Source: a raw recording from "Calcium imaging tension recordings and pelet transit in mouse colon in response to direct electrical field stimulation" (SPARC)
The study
The authors test how direct electrical stimulation of the excised mouse colon affects motility, using calcium imaging of cholinergic neurons, nitrergic neurons and interstitial cells of Cajal, three-channel tension recording, and pellet transit. The emptied colon is perfused with oxygenated Krebs-Ringer solution at 35 degrees.

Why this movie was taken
It is one of many calcium recordings, collected to sample each cell type's response; it was not chosen for what it shows and may be uneventful. Cholinergic myenteric neurons express GCaMP6f (grey, brighter when calcium rises). The middle colon is imaged in widefield while the proximal colon is stimulated at 20 Hz for 10 s. The file name gives no clear onset time. "Fp90" probably means a female aged 90 days, and "20x" the objective; neither is explained. Single panel, gamma 0.8, one fixed contrast. There are 479 frames, each the mean of 5 (about 0.3 s), from 0 to about 143 s if 0.060 means seconds per raw frame. Averaging can hide faster signals. The scale is uncertain. Movement, focus drift and bleaching are not corrected, so brightness changes need not be calcium.

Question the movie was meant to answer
Does calcium in cholinergic neurons of the middle colon change around stimulation of the proximal colon, and if so where, when and for how long?

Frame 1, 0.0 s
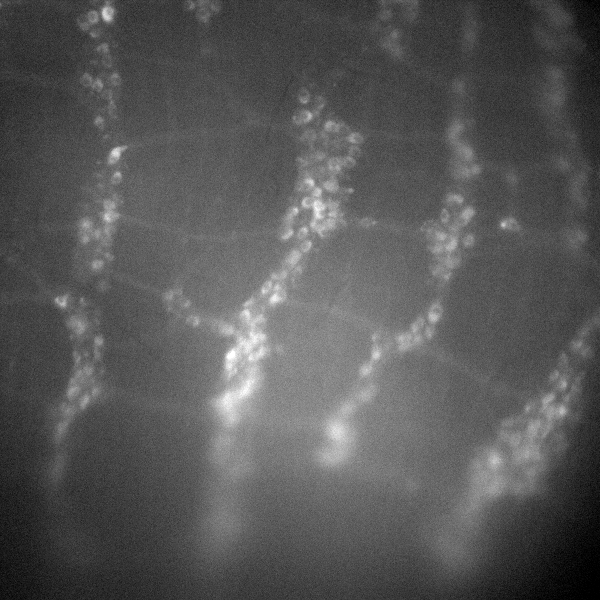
This is the myenteric plexus, the nerve network between the circular and longitudinal muscle that lets the colon coordinate movement without the brain. Only its cholinergic neurons report here. From other work, this class includes motor neurons that contract muscle by releasing acetylcholine, interneurons that relay signals up and down the gut, and some intrinsic sensory neurons. When such a neuron fires, calcium enters through voltage-gated channels and GCaMP6f brightens, decaying more slowly than the spikes themselves. Field stimulation of the proximal colon should excite axons there, so a response in the middle colon would probably have to arrive along descending axons and synapses, or indirectly through contraction stretching the wall.

The neurons sit packed in long, roughly parallel ganglia, joined by faint fibre strands that cross the gaps between them. In mouse colon, ganglia usually lie along the circular muscle, so these strands probably carry the oral–anal traffic. Many cell bodies appear as rings, as expected when the sensor fills cytoplasm but is kept out of the nucleus. A few neurons are brighter than their neighbours, but one frame cannot separate higher calcium from more sensor or overlapping cells. Several ganglia blur where the wall leaves focus. This is therefore a reference state, not proof of quiescence.

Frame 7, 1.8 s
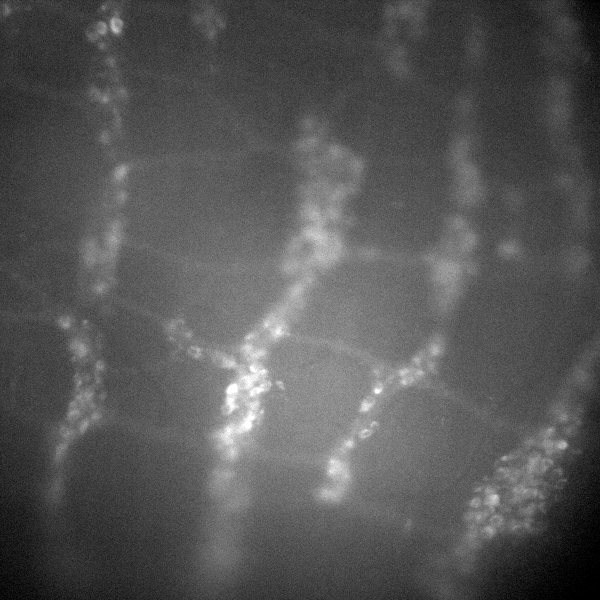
The gut wall is moving, and no neuronal calcium response can be separated from that movement. The ganglia slide together along their own long axis, quickly over the first second or so and then more slowly. They do not move as a rigid sheet: neurons in the lower central and right-hand ganglia travel about one and a half to two times as far as those in the left ganglion. The patch therefore lengthens along the ganglia, by about 5% at 1.2 s, while its width across them stays within 1%.

If ganglia lie along the circular muscle, the stretch is circumferential, so circular muscle here is probably relaxing and carrying the plexus with it. A passive pull by contraction elsewhere would look similar, as would some tilt, and without an onset time it cannot be tied to stimulation.

The upper central neurons lose their ring outlines while those in the lower ganglia gain theirs, so their apparent dimming and brightening mostly follow focus. One small cell in the lower bridging strand becomes a bright point, but its neighbours sharpen too, so it is weak evidence of firing.

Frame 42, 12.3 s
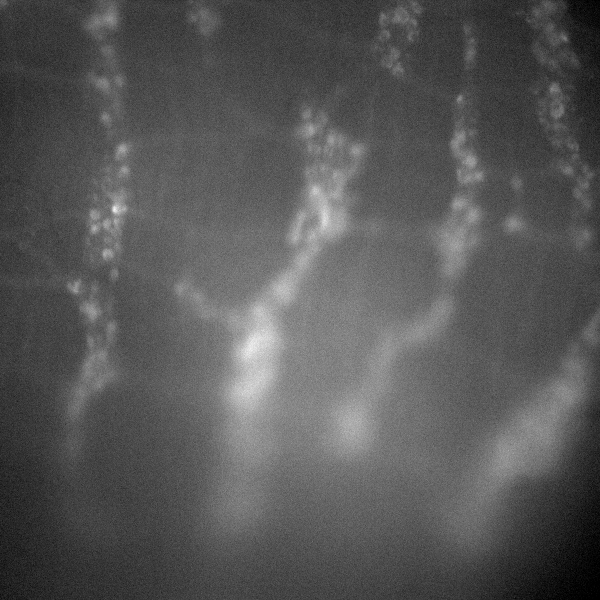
The circular muscle layer is probably contracting and relaxing in a regular rhythm. The patch shortens along the ganglia to minima at about 3.6, 8.1 and 12.6 s, 4.5 s apart, and lengthens again between them, while its width across the ganglia changes by only about 1%. The strokes grow: by 12.3 s the wall is about 12% shorter than at 10.5 s, and the lower bridging ganglion has moved much farther than the top of the central ganglion. Shortening confined to one axis is what circular muscle would produce, though tilt could add some foreshortening.

Thirteen strokes a minute is close to the pacemaker rate of submucosal interstitial cells of Cajal in mouse proximal colon, about 15 a minute (PMC7806270), so pacemaker cells probably set this rhythm. Motor neurons could still shape the size of each stroke.

No cholinergic calcium response stands out. Upper right neurons sharpen as lower ones blur, so focus explains most brightness changes. The bright small bridging cell reappears at 10.5 s when focus returns, further weakening firing as its explanation.

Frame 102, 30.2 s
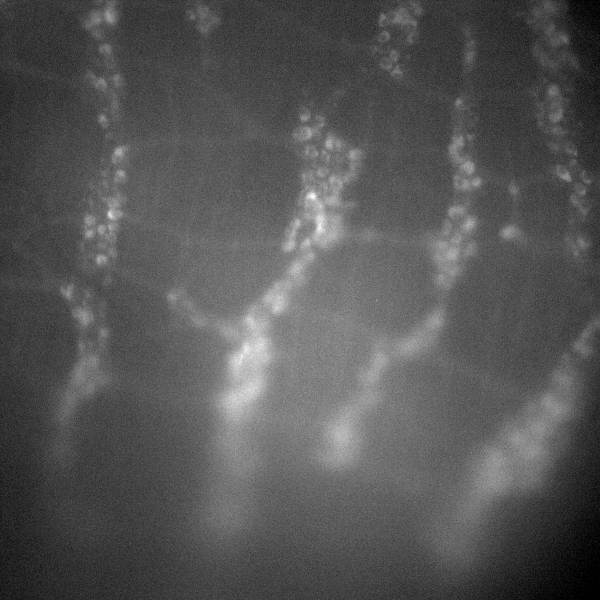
The circular muscle keeps its rhythm, with strokes as large as before. The wall reaches its shortest near 17.1, 21.5, 26.0 and 30.8 s, still about 4.5 s apart, and lengthens in between. Single strokes shorten it by roughly 6–11%, the one at 26.0 s being among the strongest so far, again almost entirely along the ganglia. So steady a period over six or more cycles favours pacing by interstitial cells over irregular motor input, although neurons could still adjust the force.

No cholinergic calcium response accompanies these strokes. Neurons and the fine strands linking the lower ganglia become clear together when the wall lengthens, as at 15.3 and 24.2 s, and blur together when it shortens, as expected from focus. A cell in the central ganglion stands out at 30.2 s, but it was already bright at 24.2 s when its neighbours were sharp, so it is not clear evidence of firing. The strokes therefore seem not to need a burst from this network, though weak firing could be hidden by the motion.

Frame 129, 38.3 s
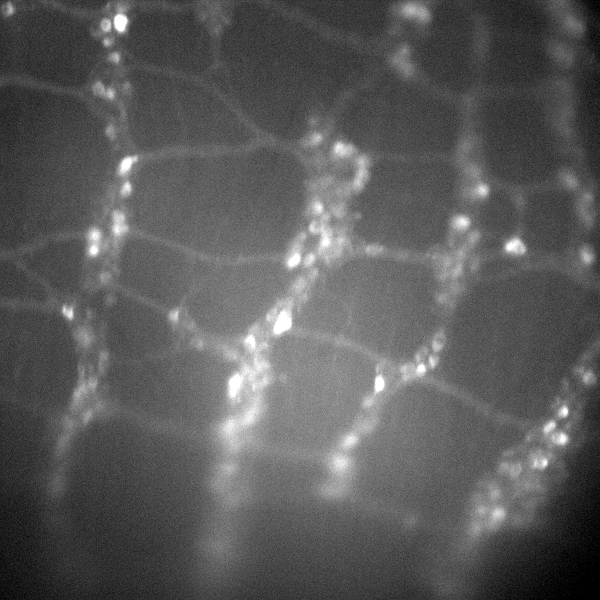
A distributed set of cholinergic neurons and their axons now raise calcium together, the first convincing response in this movie. It is beginning by 37.1 s, when the bridging strands and a few cells stand out more than at 31.7 s in a similar wall position, and is much stronger by 38.3 s. Focus cannot explain it: at 32.9 s the wall sat almost where it does now, yet the strands were faint and no cells shone like this. Even somewhat blurred neurons at the upper right brighten.

Scattered cells in every ganglion become intense while many neighbours change little, so particular neurons are recruited rather than whole ganglia. Calcium in the strands suggests axons firing between ganglia. The proximal stimulus is probably the cause: in three other colons recorded at the same rate, cholinergic or nitrergic neurons begin to brighten within about 0.6 s of the same moment, which spontaneous motor complexes would not do. Descending pathways could carry it, or backfiring of neurons whose axons project orally. The wall is only partway through recovering from a stroke at 35.0 s, and the similar stretch at 32.9 s evoked nothing comparable, so stretch alone is unlikely.

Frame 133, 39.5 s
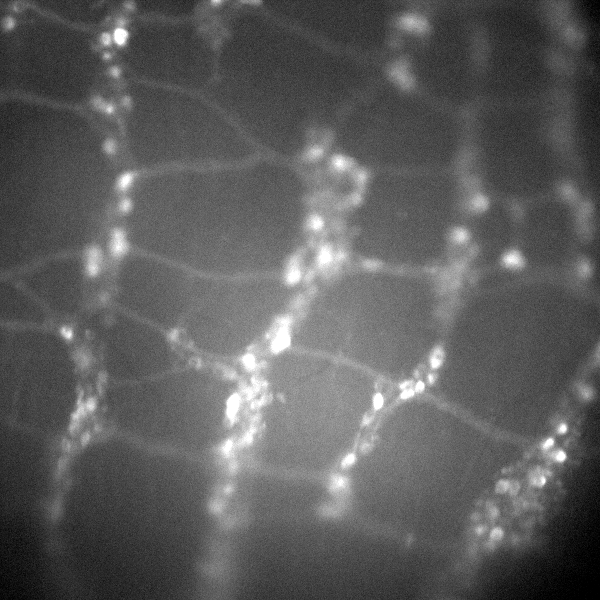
The cholinergic response holds through this interval. Most neurons that lit up by 38.3 s, such as the two intense cells in the lower central ganglion, stay bright while the wall slides, and no front of activity crosses the field. Persistence for over a second suggests repeated firing, though GCaMP6f's slow decay and saturation of the brightest cells would also prolong the signal.

Two neighbouring cells in the lower bridging ganglion brighten by 39.2 s beside a cell that was already bright, so they may be newly recruited. Fibres and cells nearby sharpen as well, so focus probably contributes, just as it blurs the upper right neurons.

The plexus travels along the ganglion axis, gradually slowing, and the lower parts move farther, stretching the left ganglion by about 2–3%. That fits circular muscle relaxing here or being pulled by contraction elsewhere, but tilt could look similar. Neuronal activation precedes this lengthening, which doesn't show that it causes it.

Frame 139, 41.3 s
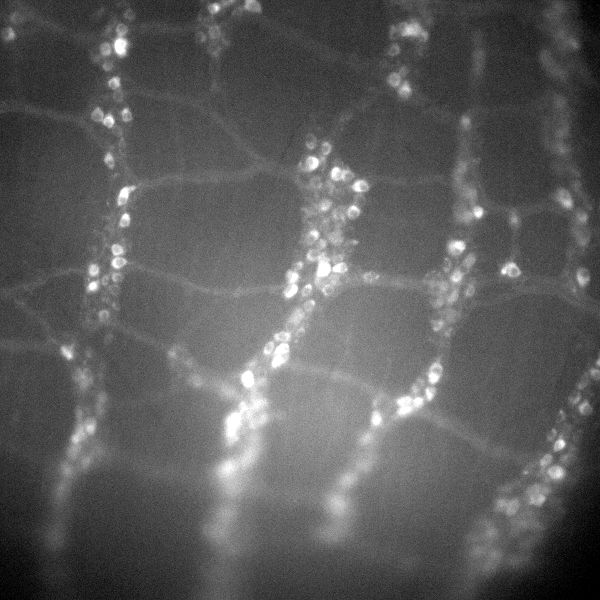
Cholinergic neurons across the plexus still carry high calcium about three seconds after the response became strong, and sharper focus now shows its cellular pattern. In the upper central and right-hand ganglia, cells with bright cytoplasm and dark nuclei sit beside much dimmer cholinergic neurons in similar focus. This supports selective recruitment, although unequal sensor expression could contribute. Newly distinct cells here are mostly revealed by focus rather than newly firing.

The response peaks near 40.1 s and eases slightly by 41.3 s: the intense pair in the lower central ganglion resolves into less saturated cells, and strands leaving the lower ganglia look fainter. Slower firing would do this, but the lower wall is also defocusing.

The muscle has meanwhile missed a beat. After strokes every 4.5 s, the last at 35.0 s, one was due near 39.6 s, yet the wall keeps lengthening through that moment, by about 3% from 39.5 to 41.3 s. Inhibitory motor neurons relaxing the circular muscle would do this, as cholinergic interneurons can excite them. This sensor cannot show that output, and passive pull or tilt could add.

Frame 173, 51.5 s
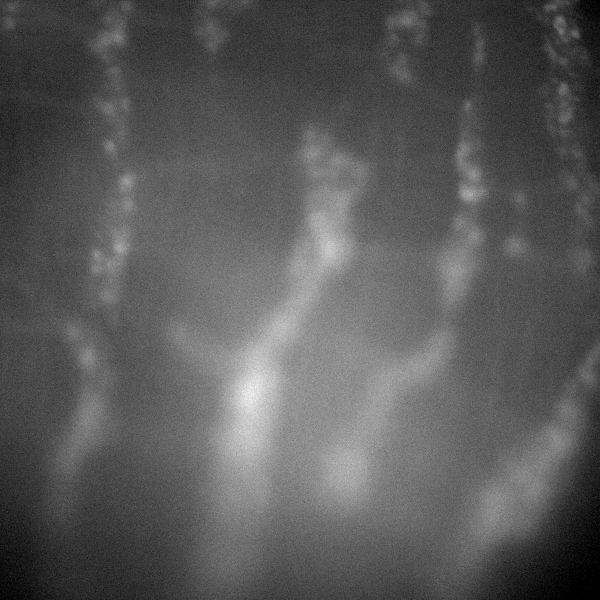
The cholinergic response persists to about 48.5 s, then falls within roughly a second. Many recruited neurons still shine at 43.1–44.6 s, and one cell in the neck of the central ganglion brightens at 43.1 s while most neighbours do not, probably firing later than the rest. By 49.7 s, with the wall placed much as at 43.1 s and cells still resolved, formerly intense neurons are dimmer rings and the strands have faded. A response of 11–12 s fits the 10 s train plus sensor decay.

Throughout it the muscle stays nearly still. The wall is held about 7% longer along the ganglia than at the start, and the 4.5 s strokes, previously 6–12%, shrink to a ripple of 1–2%. Sustained inhibition of circular muscle would explain both.

From about 50.3 s the hold gives way: the wall shortens by some 7% by 51.5 s, the lower parts moving farther, and most ganglia defocus. Neuronal calcium fell first, so this is probably a rebound contraction after inhibitory drive stops. Passive pull or tilt may contribute, and calcium at 51.5 s is largely unreadable.

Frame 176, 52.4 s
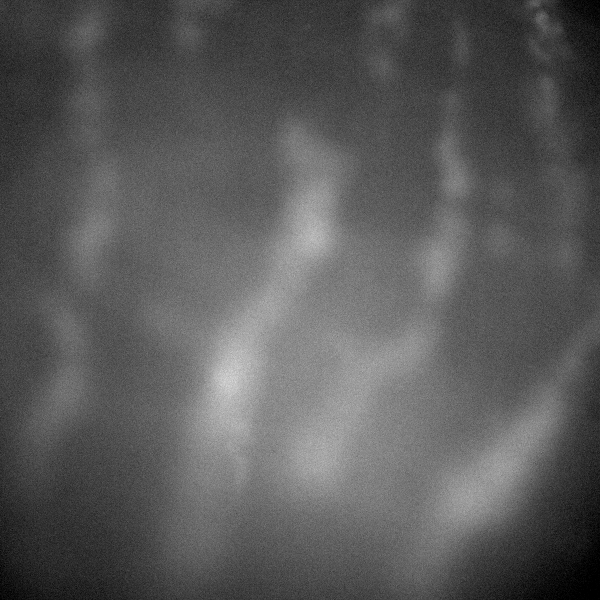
The gut wall continues to move after the response, but now with a clear component across the ganglia as well as along them. If the ganglia follow the circular muscle, the crosswise part runs oral–anal, so longitudinal muscle, or a pull from contracting neighbouring colon, probably adds to the circular motion. Local longitudinal shortening isn't evident: the ganglia drift sideways together at a fairly steady pace, and the left and right ganglia don't draw closer. Along the ganglia the patch shortens by a further 4% or so, bringing the total to about 11% in two seconds. Circular contraction within this field is therefore probably continuing, while the whole patch is also being dragged.

The wall also moves further out of the focal plane. Neurons in the left ganglion lose their outlines first, then those in the right-hand ganglia, until only a few cells at the top of the far-right ganglion stay distinct. Falling contrast here therefore can't be read as a further calcium decline. The swelling in the lower central ganglion remains brightest, but residual calcium and overlapping cells can't be told apart, and no new firing is detectable.

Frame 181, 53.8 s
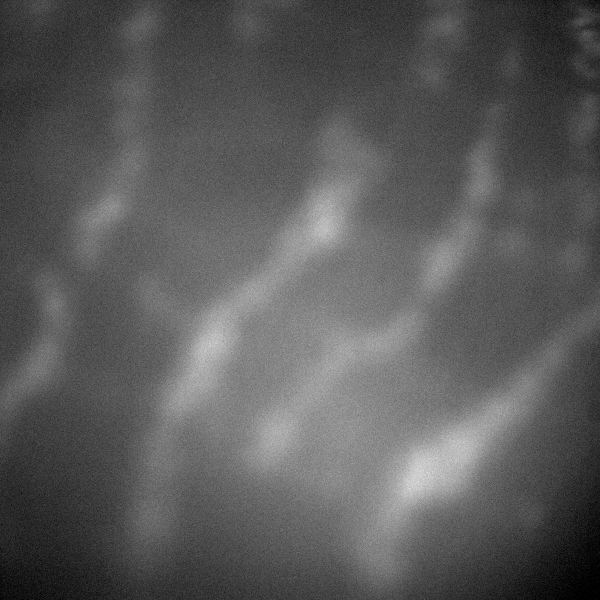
The wall is now shearing, not just drifting, so the muscle layers are probably pulling unequally around the circumference. After about 0.3 s, the upper ends of all the ganglia move one way across the ganglion axis, while the lower ganglia, already moving, travel the opposite way. The left-to-right spacing of the upper ganglia barely changes, and the middle segment of the central ganglion tilts by roughly 10–15° but keeps nearly its length. If ganglia follow circular muscle, longitudinal bundles on the two sides of the field are probably being pulled in opposite oral–anal directions, by uneven local contraction or contraction in neighbouring colon. Slight rotation contributes, and twist or tilt could add.

The lower right ganglion brightens steadily. Its outline narrows and sharpens as it leaves the dimmer edge of the field, and the lower left ganglion sharpens too, so refocusing and illumination explain much of this. A local calcium rise can't be excluded, but no individual neurons resolve and no network-wide response returns.

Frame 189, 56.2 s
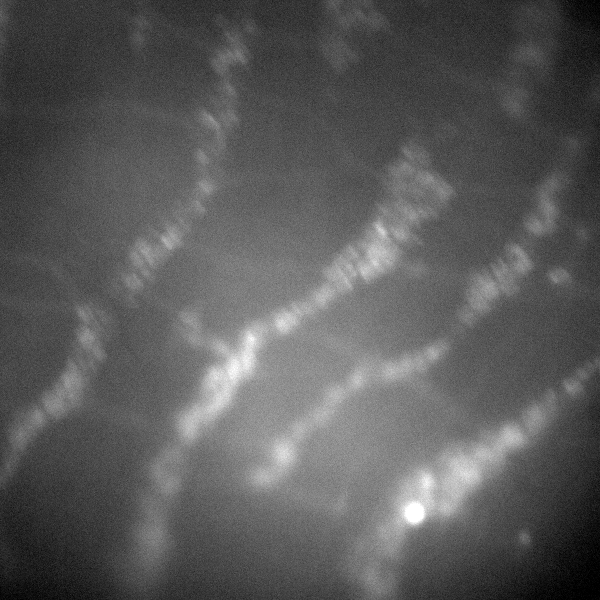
The muscle layers throw the patch through its fastest swing of the movie. The plexus is pulled up along its original axis until 55.0 s, when it covers about 13% less area than at the start, then runs back within 1.2 s. Meanwhile the shear grows to about 25°. Much of the wall refocuses while still compacted, so tilt alone can't explain it. Strong circular contraction with uneven longitudinal pull is more likely.

The cholinergic network appears largely settled: neurons reappear in every ganglion with moderate brightness, without the many intense cells seen around 38 s, and strands return with focus but stay faint.

Two neurons are exceptions. One midway along the left ganglion stands out from 54.4 to 55.3 s, then merges with its neighbours as they sharpen. A neuron-sized body in the lower right ganglion emerges by 55.3 s and is a saturated, solid spot by 55.6–55.9 s. Both may be firing, perhaps in response to the distortion, but refocusing, excess sensor or a damaged cell could also give the steady brightening, and saturation could hide the nucleus. The crosswise stripes in the ganglia are probably partly motion smear.

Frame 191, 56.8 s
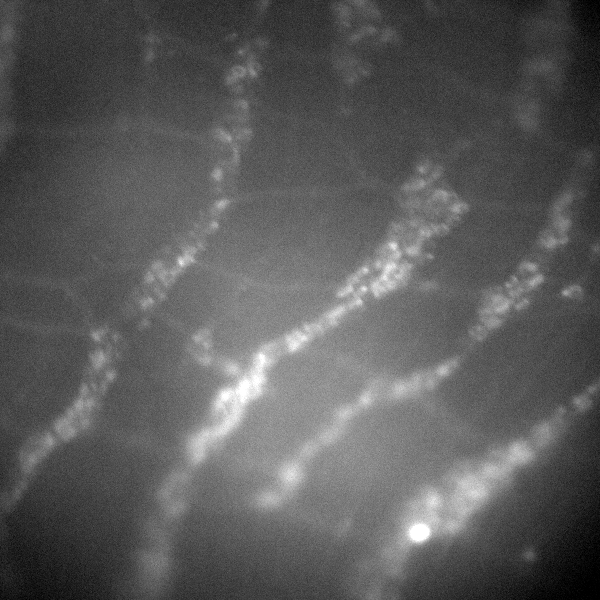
The wall is now being carried more as one sheet, and the cholinergic network remains settled. All ganglia move the same way, across their own tilted axis, faster before 56.5 s than after, so the uneven pull between the upper and lower regions has eased. Because shear has turned the ganglia by about 25°, this is not simply an oral–anal shift: the larger part of the motion still runs along their original, probably circumferential, direction, as if circular muscle were releasing after its strong stroke. The patch lengthens by about 2%, which fits that, though passive pull or tilt could do the same.

Slowing and better focus resolve individual neurons in the upper and left ganglia, replacing the stripes and confirming that those were largely motion smear. These neurons show uneven but moderate sensor brightness, without the widespread intense cells of the response. Strands sharpen along with the cell bodies, so renewed axonal firing is not indicated.

The single saturated cell in the lower right ganglion stays saturated while its neighbours remain blurred. That fits chronically high calcium or excess sensor, although sustained firing remains possible.

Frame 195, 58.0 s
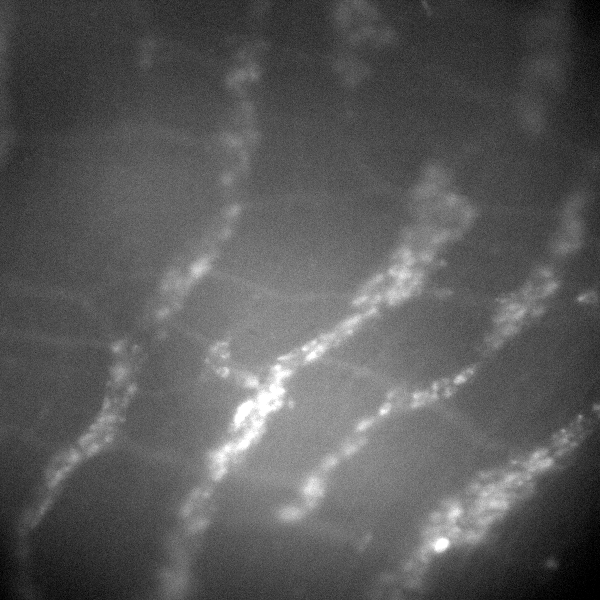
The saturated neuron in the lower right ganglion is probably coming down from a calcium transient. It stays solid to about 57.4 s, then its saturated area shrinks by 58.0 s while neighbouring neurons sharpen. This makes constantly high calcium or excess sensor less likely than I suggested earlier, although refocusing also tightens the spot and saturation hides its true peak.

Cells in the swelling of the lower central ganglion brighten by 57.4 s and two become solid and saturated. Local firing is possible in this group, which was intense during the earlier response, but its surroundings come into focus too. No network-wide recruitment returns: strands stay faint and no comparable cells appear elsewhere.

The wall continues in the same direction, mainly across the ganglia, and lower regions travel about twice as far as upper ones. The left and central ganglia rotate slightly but nearly keep their length, favouring uneven longitudinal pull or tilt over strong circular contraction. Tilt would also explain the upper neurons blurring as the lower ones sharpen.

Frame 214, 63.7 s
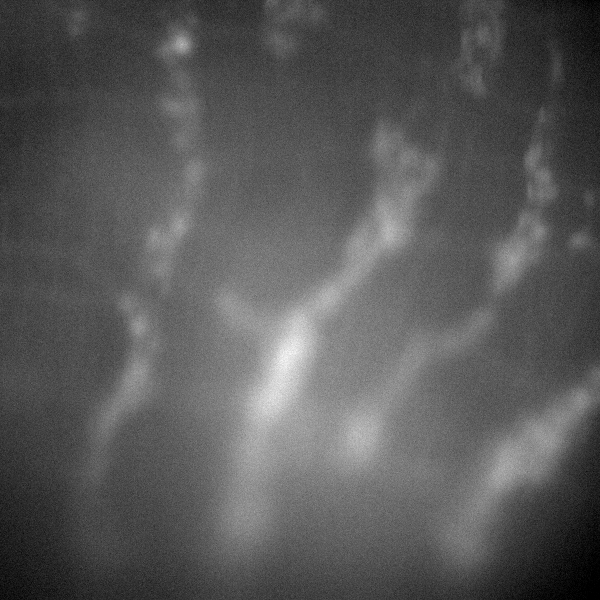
The muscle layers turn and shorten this patch of wall again, while the cholinergic network stays mostly settled. From about 59 to 62 s the upper ganglia slide across their axis while the lower regions lag or move the opposite way. The ganglia therefore become more upright, suggesting unequal longitudinal pull. In the last second the plexus moves quickly along the ganglia. By 63.7 s the central ganglion's upper lobe and lower swelling are roughly a tenth closer than at 58.0 s, as circular contraction or tilt would produce, and blur spreads upward from the lower ganglia.

The formerly saturated lower-right neuron fades by 58.9 s and no longer stands out at 59.8 s, although nearby cells remain resolved. This strengthens the case for a single-cell transient, with focus a lesser contributor. At 61.9 s the upper neurons are sharp, mostly moderate rings, so no widespread recruitment has returned.

One cell near the top of the left ganglion stands out by 63.7 s despite blurring neighbours, possibly because it begins firing. The lower central glow is unreadable as calcium.

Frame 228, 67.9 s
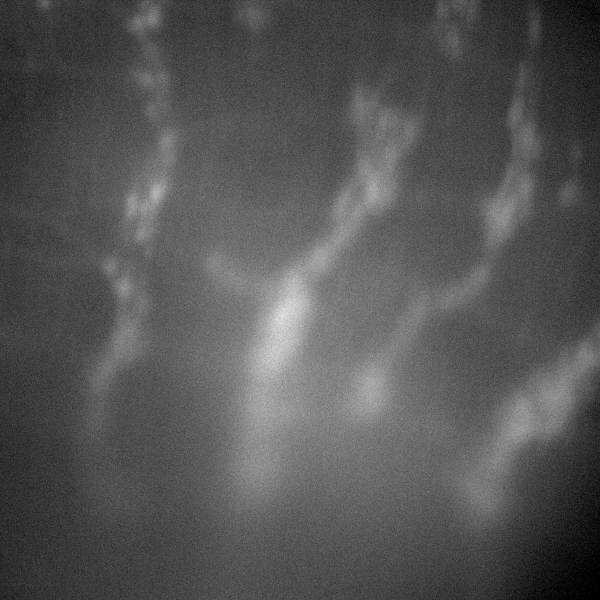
The muscle layers complete another quick pull, release and pull, while the cholinergic network stays mostly settled. The plexus moves along the ganglia until 65.2 s, drifts back until about 67.0 s, then moves the first way again within a second. The patch is shortest near 64.0 s, lengthens by a few percent by about 66 s and shortens by about 6% by 67.9 s. Circular muscle relaxing and recontracting would do this, though passive pull or tilt would look similar. About 4 s separates the two shortenings, so the rhythm that ran before the neuronal response is returning.

Neurons and strands sharpen together at 65.2–66.4 s and blur together by 67.9 s, so focus explains most brightness changes. While sharp, most cells are moderate and strands faint, unlike the response near 38 s. The lower central glow resolves into a crowded, brighter group of cells, so cell overlap probably adds to it.

The bright cell at the top of the left ganglion is carried out of view near 65.2 s and is still brighter than its neighbours when it returns at 67.0 s. A brief transient is therefore not shown. A pair farther down brightens at 67.3 s, but its neighbours sharpen too, so firing is unproven.

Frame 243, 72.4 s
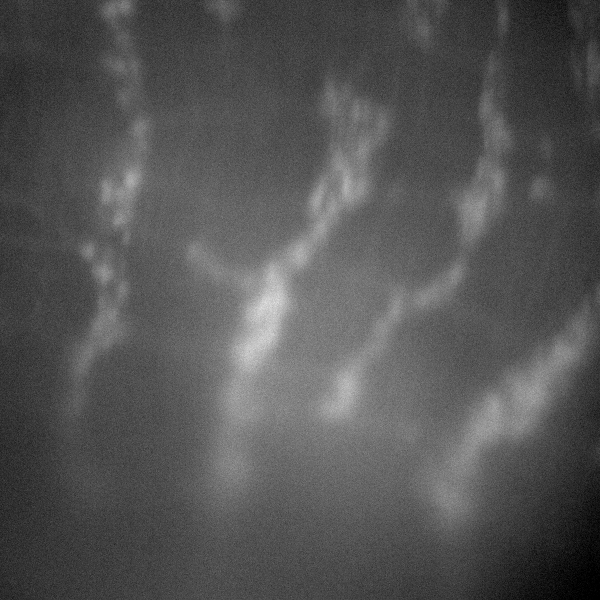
The muscle layers repeat much the same pull and release as in the last interval. The plexus continues along the ganglia until about 69 s, drifts back more slowly until 71.8 s, then is pulled the first way again within 0.6 s. The patch is shortest at 67.9 and 72.4 s, 4.5 s apart, and changes length by about 6%. That is the spacing seen before the neuronal response, so the circular muscle has probably resumed the same pacemaker-driven rhythm, most likely set by interstitial cells, though motor neurons or a pull from neighbouring colon remain possible. All the ganglia also drift steadily sideways, probably through oral–anal movement.

The cholinergic network stays settled. While the wall is in focus from 69.4 to 71.8 s, neurons are mostly moderate rings and the strands are faint, so these strokes occur without obvious widespread recruitment, though weak motor neuron firing could be missed. The left ganglion's bright pair still stands out at 72.4 s, suggesting persistent brightness rather than a brief transient.

